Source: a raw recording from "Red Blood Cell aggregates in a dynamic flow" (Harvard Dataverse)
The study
Human red blood cells in their own plasma flow through a microchannel, where a second fluid stream entrains and shears the blood layer. Two samples (#6 at 23 °C, #11 at 37 °C), three hematocrits (5, 10, 15%) and five flow rates were filmed, one recording each, to detect aggregates automatically and label them by size.

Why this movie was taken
It is one condition of that series: sample #6, 15% hematocrit, 23 °C, 7.5 µL/hr, listed shear rate 7.5/s. Transmitted light, 20X, single view cropped to the blood layer (entraining fluid above, wall below; inferred). Only the authors' processed version exists. The tint is not a stain or an identity; it codes detected size in each frame: blue small, green medium, red large (order inferred, limits unknown). Small black circles appear to mark centroids. Touching or overlapping cells can be tinted as one object, so a colour change need not mean binding or break-up. Motionless specks are probably dirt. About 0.54 µm/pixel (inferred). 60 frames, 0.125 s apart, 0 to 7.4 s, subsampled from 160 frames/s. Flow is right to left (inferred). Time since flow onset is unknown; no stimulus is recorded.

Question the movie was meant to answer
In this condition, what sizes of red cell aggregate does the method detect, where in the layer are they, and do they change as the blood flows?

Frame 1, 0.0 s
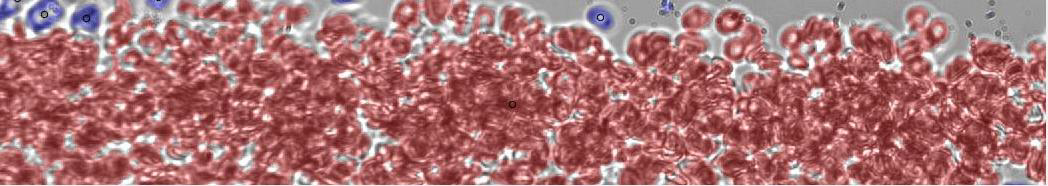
Human red cells are suspended here in their own plasma, whose large proteins, chiefly fibrinogen, make them reversibly sticky. In other work, slow-moving cells stack face to face into rouleaux, either because proteins bridge neighbouring membranes or because protein depletion between them draws them together, and shear can pull the stacks apart (PMC5554189). A second stream, buffered saline in the group's published set-up (PMC6053157), entrains this layer along the wall, so the recording probes the balance between attraction and shear at a low listed rate of 7.5/s, where aggregates would be expected to persist.

In projection the cells cover the layer almost completely, with only narrow, irregular gaps. At 15% hematocrit most of the volume must still be plasma: if this channel is about 60 µm deep, as in that set-up, roughly three cells would lie over each point, so the pale gaps are probably places with few cells through the depth. Many interior cells appear as thin streaks, probably discs tilted or edge-on, some perhaps stacked. The method joins nearly all of them into one large object, which overlap alone could produce. Along the boundary, cells with pale, dimpled centres project in small clumps still counted with the mass, while a few separate cells are classed as small. Round cells measure about 13 µm across at the assumed scale, against about 8 µm for a human red cell, so the distances and speeds given here are probably a third or more too large. Whether these contacts survive flow remains open.

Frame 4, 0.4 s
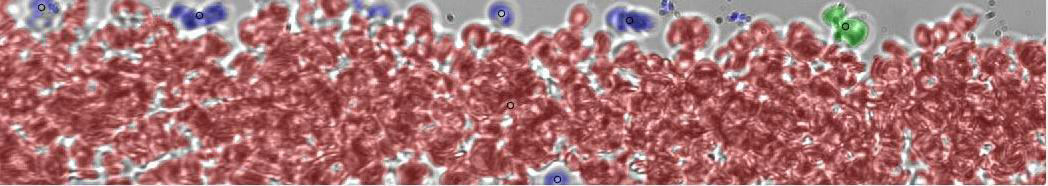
The blood layer is being carried along while its cells stay in overlapping contact. A lone cell at the boundary moves steadily leftward at roughly 140 µm/s, drifting slightly toward the entraining fluid, which supports the inferred flow direction. In the interior, narrow gaps open, close and change shape, so neighbouring cells are probably sliding and tilting past one another, side by side or at different heights, rather than travelling as a rigid mass. The method still joins nearly all of them into one large object.

One pair of cells projecting from the boundary is especially informative. It travels downstream with its members side by side, yet is first counted with the large mass, then partly as a small object, and finally as medium. Two clumps near the downstream end are likewise counted as medium, each for a single frame. Those changes reflect visible contact with neighbours more than assembly or break-up. The pair's persistence fits weak, plasma-mediated adhesion holding against local shear, but two cells carried at the same speed would look similar over this short interval.

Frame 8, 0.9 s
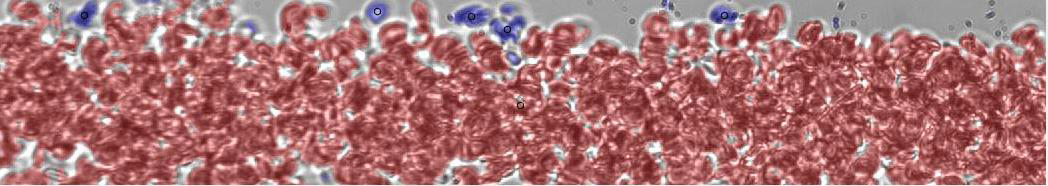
Shear is rearranging the cells at the free boundary while the interior stays in near-continuous contact or overlap, still counted as one large object. The lone cell keeps moving at about 130 µm/s as its outline changes from round to narrow to round again, so it is probably tumbling: its disc turns edge-on and then face-on as fluid drags its two sides unequally. A cell behind it travels faster, near 170 µm/s, and closes their gap from roughly 43 to 23 µm. Such velocity differences bring cells together as well as pulling them apart.

The pair followed earlier now weakens the case for firm adhesion. Still medium at 0.5 s, when a second edge clump is also briefly medium, it then changes: its member nearer the entraining stream moves ahead by about a cell width and is counted as small, while its partner is grouped with the mass. They remain close, so they may be sliding along each other over a weak attachment, or may never have been bound.

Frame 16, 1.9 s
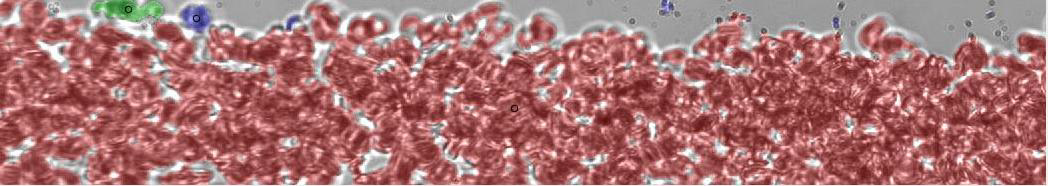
The boundary cells keep travelling with the stream while the crowded interior stays in contact as one large object, with plasma gaps still changing shape. The new medium-sized object is probably not a newly bound aggregate. Two boundary cells about 20 to 25 µm apart are each counted as small, then joined as one medium object without clearly drawing closer. What appears to be the same group, carried at about 150 µm/s, is next absorbed into the large count and is now medium again. Binding and breaking could cycle within half a second, but intermittent contact or overlap with neighbours explains these switches more simply. The group staying together may reflect weak plasma-mediated attachment, or simply a shared speed.

Upstream, another small clump bulges into the entraining fluid and moves along without scattering, so local shear does not immediately separate its cells. The method shows no sustained shift in aggregate size; at this hematocrit, crowding still masks whether contacts are adhesive.

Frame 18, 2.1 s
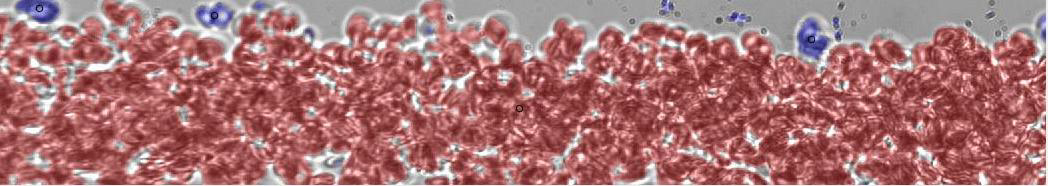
The layer keeps flowing as a loosely deforming mass, slowest by the wall and fastest in its middle. Features average about 60 µm/s beside the wall, 170 to 190 µm/s roughly two thirds of the way to the entraining fluid, and only 130 to 145 µm/s at the free edge. The wall drags on the near cells, as expected; the lagging edge is probably made of cells lying close to the channel floor or ceiling, where flow is also slowed. The wall-side gradient is near 2/s, gentle enough for weak contacts to survive. In the interior, several gaps line up into one oblique channel, because neighbouring clusters shift apart or because cells at different heights slide past each other.

The medium group near the downstream end comes apart into separately counted small objects, its last cell falling from about 18 to 28 µm behind the others by 2.0 s. This weakens the case for attachment. Upstream, the bulging clump travels steadily at about 130 µm/s, then is counted as small, apart from the mass. It still appears to contain at least two cells, so "small" need not mean a single cell, and losing contact with the layer did not scatter them.

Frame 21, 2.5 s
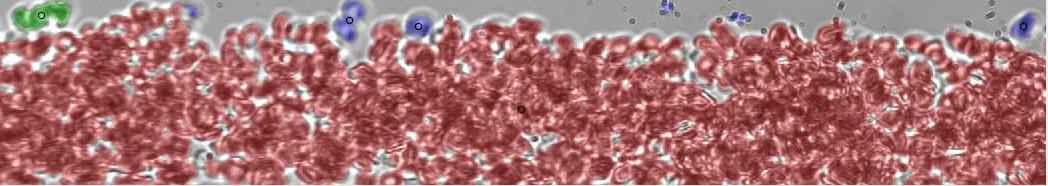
Velocity differences within the blood layer are now bringing cells together. Near the downstream end, a two-cell group at the free edge, followed tentatively, travels at about 200 to 220 µm/s, while nearby edge cells move at roughly 110 to 135 µm/s. It catches a slower cluster ahead, and the combined group is counted as medium. Unlike the earlier medium count, this one accompanies a visible approach, so shear has probably produced an encounter. Whether plasma proteins then hold the cells together, or they merely overlap as one passes the other, needs longer contact to tell. The faster pair may lie nearer mid-depth in the channel, where flow is quicker.

The bulging clump keeps moving at about 125 µm/s and is counted with the mass again, still without scattering. Another projecting group switches between the large and small counts almost every frame while changing little, so its contact is marginal. Interior plasma gaps keep rearranging, but the crowded mass stays connected.

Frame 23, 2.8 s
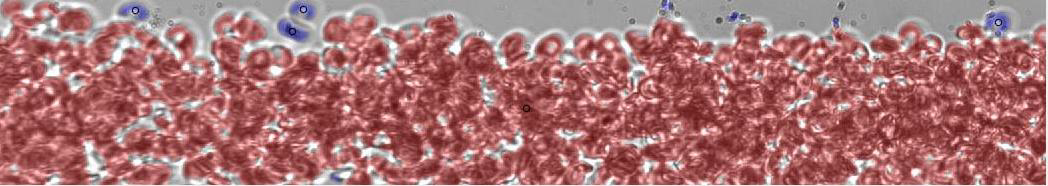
Two cells projecting from the free edge are losing visible contact while still travelling together. They begin as one small object; the deeper member is then counted with the mass, and now both are small, separated by a clear plasma gap. Their centres have moved apart only slightly, from about 12 to 13 µm, and each advances at roughly 115 µm/s. Any plasma-mediated attachment was probably weak and may have yielded, but two unbound cells tilting as they drift at a shared speed would look much the same.

The combined group downstream is grouped with the mass again as it leaves view, so whether that encounter produced lasting adhesion stays unresolved. Near the wall, a cell or small cluster beside an opening plasma pocket is briefly counted as small and moves at about 110 to 120 µm/s, nearly twice the 60 µm/s typical beside the wall. It probably lies nearer mid-depth than its slower neighbours, so the flow varies through the depth as well as away from the wall. Elsewhere pockets reshape, but the interior remains one connected large object.

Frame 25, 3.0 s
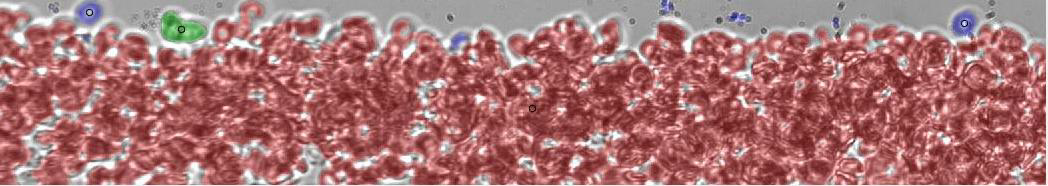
The free edge is keeping a small clump together while shear slides it past slower neighbours. The new medium object is probably not the separated pair rejoining: it traces back to a neighbouring clump just downstream, counted with the mass, then as small, then as medium. This clump advances at about 120 µm/s and its outline turns from compact to oblique to L-shaped, so its two or three cells are probably rotating together. Weak plasma-mediated adhesion would explain their cohesion, though shared speed still could.

The followed pair is counted with the mass again. Its outer member keeps to about 107 µm/s and draws level over the deeper one before that cell becomes hard to distinguish, consistent with shear sliding them past each other.

The clump gains on a lone cell ahead moving near 95 µm/s, while an upstream edge cell makes only about 70 µm/s, perhaps because it lies nearer the channel floor or ceiling. The interior remains one connected mass.

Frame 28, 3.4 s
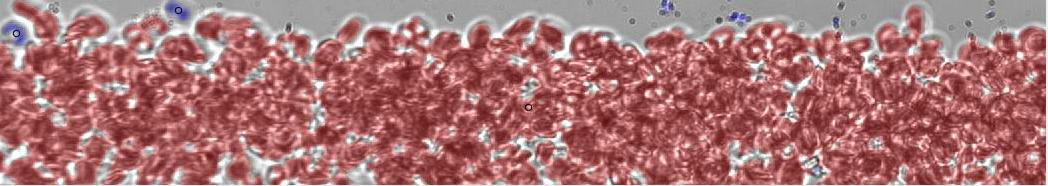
Uneven flow is carrying edge cells past one another, so contacts with the layer form and lapse without a sustained size change. The medium clump, followed tentatively, moves at about 130 µm/s and is now counted with the mass. It closes on the lone cell ahead, which travels near 90 µm/s, from roughly 47 to 32 µm. That lone cell narrows from a round outline, as does the slow upstream cell, still moving at about 70 µm/s; both are probably tilting or tumbling in shear.

The outer member of the followed pair continues alone at about 105 µm/s and is counted as small, while its partner can no longer be followed reliably. Firm adhesion therefore looks unlikely. Several of the outermost cells lag cells slightly deeper in the layer, as expected if they lie near the channel floor or ceiling. Plasma gaps keep rearranging, but the interior remains connected.

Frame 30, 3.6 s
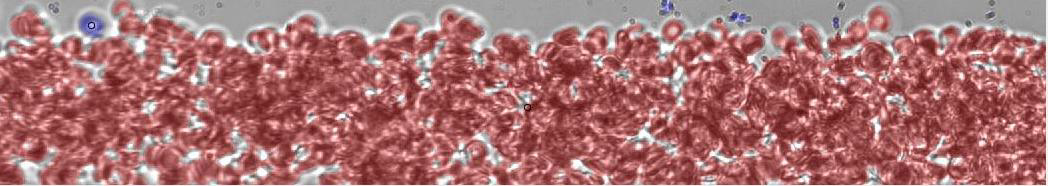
Cells at the free edge keep touching and leaving the crowded layer without any sustained gain or loss in aggregate size. Two neighbouring edge cells, carried at about 130 µm/s, are first counted with the mass, then as small. A frame later the leading one is counted with the mass again while the trailing one stays small, so these switches probably reflect passing contact. The outer member of the former pair continues at about 115 µm/s and is also grouped with the mass, though motionless specks beside it may help bridge it to the layer.

The slow upstream cell still moves at only about 75 µm/s, turning from a narrow, upright profile to a round one with a pale centre. That strengthens the case for tumbling. A deeper neighbour, followed tentatively, passes it at about 100 µm/s, again consistent with different heights in the channel.

Inside the layer, an elongated plasma gap breaks into small pockets as clusters shift, yet the crowded mass remains connected, so adhesion stays unproven.

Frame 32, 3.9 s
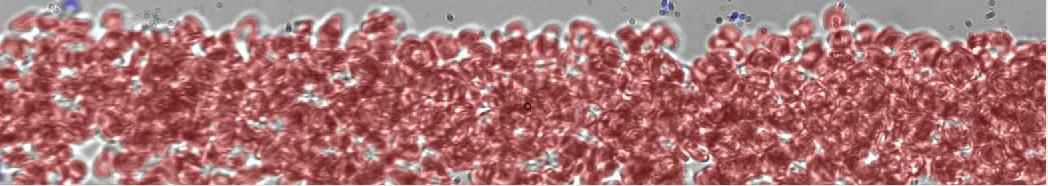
The crowded layer is still shearing unevenly, and its free edge gains a gap without shedding a visible aggregate. Cells flanking a narrow cleft are carried together at about 165 µm/s, and the cleft becomes a notch roughly 17 µm wide. Probably a slower cell between them lagged, although rupture of weak plasma-mediated contacts remains possible.

The slow upstream cell, now at about 85 to 95 µm/s, is counted as small, then with the mass as it passes motionless specks, which may bridge the count. Conversely, the former pair's outer member holds about 107 µm/s and becomes small again as it drifts toward the entraining fluid and past the specks. Neither change requires binding or breakage.

Of the two downstream edge cells, the trailing one keeps about 130 µm/s while its outline goes from round to oblique and elongated, again suggesting tumbling. A projecting clump travels at about 160 µm/s without scattering, so some edge cells stay grouped, while the interior remains one large object.

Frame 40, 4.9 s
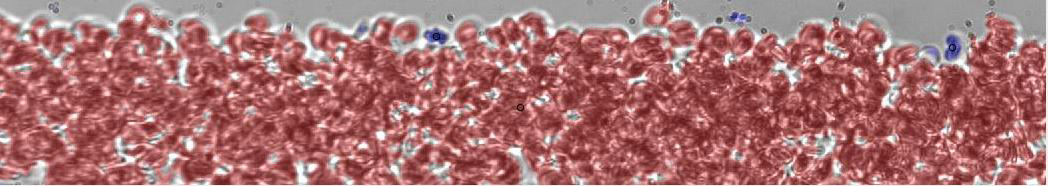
Shear is drawing a slow outer cell out of contact with the layer, with no lasting change in aggregate size. It is the same slow upstream cell that tilted earlier; it now projects into the entraining fluid and makes about 95 µm/s, while the clump just downstream pulls ahead at roughly 130 to 160 µm/s. From 4.6 s it is counted as small, and by 4.8 s a clear gap separates it from the layer, yet at 4.9 s it is large again, probably because an edge cell from upstream has caught up and touches or overlaps it. Its easy separation argues against firm adhesion to the clump downstream.

Gaps in the edge also close: a depression between two groups, followed tentatively, narrows from about 30 to 14 µm as upstream cells catch up. Elsewhere, cells in edge notches are newly counted as small, including an upstream one, tentatively moving at about 140 µm/s, that had just been part of the mass. The deeper layer still forms one connected object.

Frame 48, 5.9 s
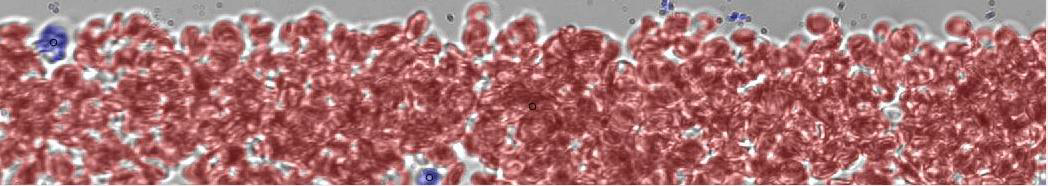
A short stack of cells now rides along the free edge without coming apart, the clearest rouleau-like form so far. It projects into the entraining fluid as about three or four parallel bars, like discs seen edge-on, from 5.0 s. It travels at about 175 µm/s, rocking as it goes, and its bars keep their spacing through 5.6 s before neighbours partly hide it. Plasma-mediated face-to-face adhesion is the likeliest reason, since nearby cells slide past one another at this edge. The method counts it only as part of the mass.

The slow outer cell behaves differently. It makes about 95 µm/s as its outline goes from round to narrow and oblique, then round again, so its disc is probably tumbling. It is counted as small at 5.1, 5.5 and 5.8 s, then with the mass at 5.9 s as a cell beneath it comes into contact or overlap.

Deeper down, one small interior cluster is set apart at 5.4 s and merges again by 5.5 s. A cell beside a plasma pocket near the wall is now counted as small, as is a downstream edge clump of several cells. Nearly everything else stays connected, whether bound or merely overlapping.

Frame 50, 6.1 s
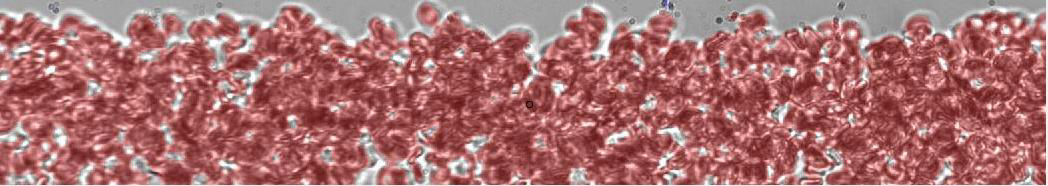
Faster neighbours are overtaking the slow outer cell, giving it brief contacts rather than a lasting partner. The cell beneath it, followed tentatively, runs ahead at roughly 200 to 220 µm/s while the outer cell makes about 110 µm/s, so at 6.0 s the outer cell stands clear and is counted as small. That argues against the 5.9 s contact having been firm adhesion. Behind it comes what is probably the same short stack, reappearing at 6.1 s with parallel bars after moving near 180 µm/s. If so, its cells have held together for about a second while others slipped past. At 6.1 s the outer cell is counted with the mass again. An upstream edge cell at about 85 µm/s makes the same switch from large to small and back.

Near the wall, the cell beside the plasma pocket is again grouped with the mass as neighbours close around it; the pocket travels at only about 100 µm/s. A plasma cleft also reaches inward from the edge without freeing an aggregate. By 6.1 s nearly every cell belongs to the large object, which probably reflects overlap and contact more than growth by binding.

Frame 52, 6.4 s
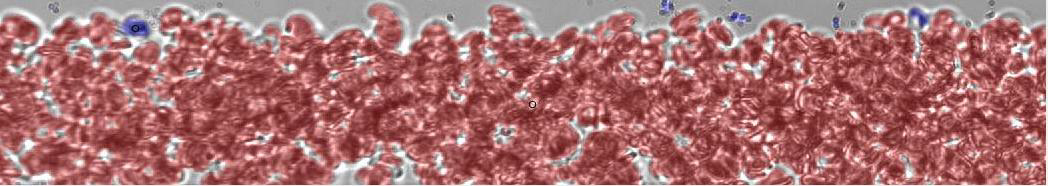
Uneven flow keeps reshuffling contacts at the free edge, yet one stack holds together. The rouleau-like stack, still showing parallel bars as it tilts, travels at about 190 µm/s and gains on the slow outer cell, narrowing their separation from roughly 88 to 62 µm. Its lasting shape makes adhesion more likely than shared speed alone. The slow outer cell makes about 85 to 100 µm/s as its outline flattens obliquely, then lies over a neighbour in a hooked projection counted with the mass. Near the wall, a plasma pocket, followed tentatively, travels at only about 60 µm/s, as expected where the wall drags on the fluid.

Downstream, an edge cell or small group is counted as small after plasma spreads around it, while an upstream cell is set apart above a narrow cleft; both probably reflect lost contact rather than shed aggregates. Several motionless specks are also counted as small. Deeper in the layer, a few parallel bars could be another short rouleau, but overlapping tilted discs could look the same.

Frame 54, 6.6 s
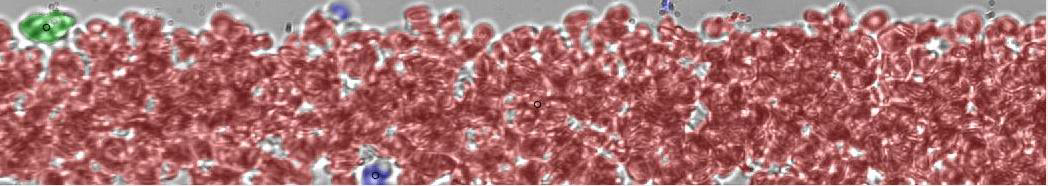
Shear is again pulling a faster neighbour out from under the slow outer cell. The pair starts as a hooked projection, stands briefly like a short stack, then comes apart: the lower cell, followed tentatively, runs ahead at about 135 to 150 µm/s while the outer one makes only 75 to 95 µm/s and ends up counted as small. Another brief contact without a lasting partner argues against firm adhesion here. The rouleau-like stack behind contrasts with it: its parallel bars stay together at about 185 µm/s as it closes from roughly 62 to 42 µm. So edge cells appear to include both transient contacts and at least one durable group.

The medium object at the downstream edge probably traces to an elongated group just counted as small, carried at about 135 µm/s; plasma around it and fuller detection explain the change without new binding. Near the wall, a cell between plasma pockets moving at about 50 to 70 µm/s is set apart, supporting slower flow there. Upstream, thin seams now outline several cells, which may be opening clefts or cells coming into focus; the mass stays connected.

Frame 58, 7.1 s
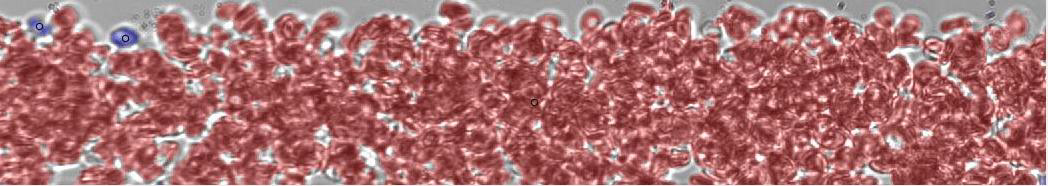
Uneven flow has brought a new neighbour to the slow outer cell, again with no lasting change in aggregate size. That cell stands clear of the layer through 7.0 s, moving at about 100 to 120 µm/s and counted mostly as small. The rouleau-like stack behind travels at roughly 180 µm/s and still shows parallel bars at 6.9 s, narrowing their separation to about 16 µm. At 7.1 s the two touch or overlap and are counted with the mass. The meeting shows only an encounter, but the stack itself has kept its form long enough to suggest plasma-mediated binding among its own cells.

Inside the layer, a plasma slit parallel to the flow, followed tentatively, travels at about 155 µm/s, lengthens, then breaks up, as if rows of cells slide past each other. Cells set apart near the wall probably move slower. Downstream, pockets link into an oblique, branching channel, and an upstream cleft widens. Clusters may be parting along weak contacts, or cells at different heights may simply be moving out of line; no large aggregate detaches.

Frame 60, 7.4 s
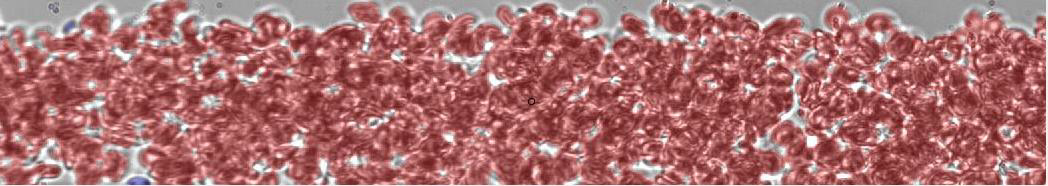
The blood layer ends the recording connected as it began, in one large object, but with fewer cells standing apart at its edge. Separately counted small objects average about one per frame over the last second, against about five in the first. The two seen at 7.1 s are no longer separate at 7.3 s; the layer probably regained contact with them or carried them out of view. At this speed the layer crosses the view in roughly four seconds, so this may be mere variation in which cells pass rather than growth by binding. At the upstream edge, a leading cell makes about 85 to 100 µm/s while one behind, followed tentatively, makes about 130 µm/s, closing from roughly 17 to 12 µm: another encounter, not proof of binding.

Deeper down, the downstream plasma channel breaks into pockets, whereas upstream ones link into a branching channel about 50 µm long. Clusters may shift apart along weak contacts, yet none detaches. One cell or small cluster at the wall is counted as small. Plasma-mediated attraction may help hold the layer together, but overlap through the channel depth at 15% hematocrit explains the large count as well.

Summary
Human red cells in plasma can be held together by weak, reversible, protein-mediated attraction, which shear opposes. Here an entraining stream drags a layer in which nearly all cells touch or overlap in projection from 0.0 to 7.4 s. Flow is slowest beside the wall (about 65 µm/s), fastest roughly two thirds of the way out (about 170 µm/s) and slower again at the free edge (about 140 µm/s), where individual cells make 60 to 220 µm/s. These differences bring neighbours together and separate them: a faster group catches a slower cluster at 2.5 s, an edge pair loses visible contact at 2.8 s, and one slow outer cell meets and loses neighbours from 4.6 to 7.1 s. One group holds: a short stack of parallel bars, probably a rouleau, rides the edge at about 180 µm/s from 5.0 to 7.0 s, partly hidden midway. Plasma gaps open, join and break up (2.1, 3.6, 7.1, 7.4 s), as clusters part or cells at different heights slide past one another. No large aggregate visibly detaches. Absolute distances and speeds are probably a third or more too large, because round cells measure about 13 µm at the assumed scale.

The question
The movie answers partly. The method detects one large object filling the layer in every frame. Small objects are few and mostly at the free edge, with some near the wall; motionless specks are sometimes counted too. Medium objects appear in nine of 60 frames, eight of them by 3.0 s (0.1 to 0.5, 1.5, 1.9, 2.5, 3.0, 6.6 s). Small objects fall from about five per frame in the first second to about one after 3.8 s. That is a real change in the count, but the layer crosses the view in about four seconds, so it may only reflect which cells passed; a companion 10% recording of this sample drifts the other way. True aggregate size is not resolved. The group's published channel was 60 µm deep, and overlap of aggregates in different planes affected detected sizes (PMC6053157). Companion recordings agree: at 5% hematocrit and slower flow the same sample separates into many objects, with obvious long rouleaux, whereas at 15% and a listed 18.4/s it is still one large object. The large class therefore says little about adhesion here.

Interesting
First, one outer cell, followed from 3.0 to 7.1 s, alternates between round and narrow outlines and speeds up from about 70 to 120 µm/s. Tumbling is probable, as expected for red cells at low shear in plasma; its acceleration may mean it is drifting away from the channel floor or ceiling into faster fluid. Tracking its orientation and focal height at full frame rate would test both.

Second, the edge stack keeps its parallel bars while slower neighbours slip past by tens of µm/s. Shared speed could mimic this, but over about two seconds adhesion is likelier; confidence is moderate, because identity is tentative around 5.8 to 6.0 s. Comparing plasma with non-aggregating buffer at matched viscosity and shear would separate these.

Third, speed rises from the wall into the layer at about 2.4/s, a value independent of the distance scale, below the listed 7.5/s. The group measured shear at the channel mid-plane (PMC6053157), whereas this view mixes in slower cells near floor and ceiling, which may also explain why the free edge lags. Attraction there may be opposed by less shear than listed. Confidence is low to moderate; depth-resolved velocimetry with tracer particles would map the local shear.

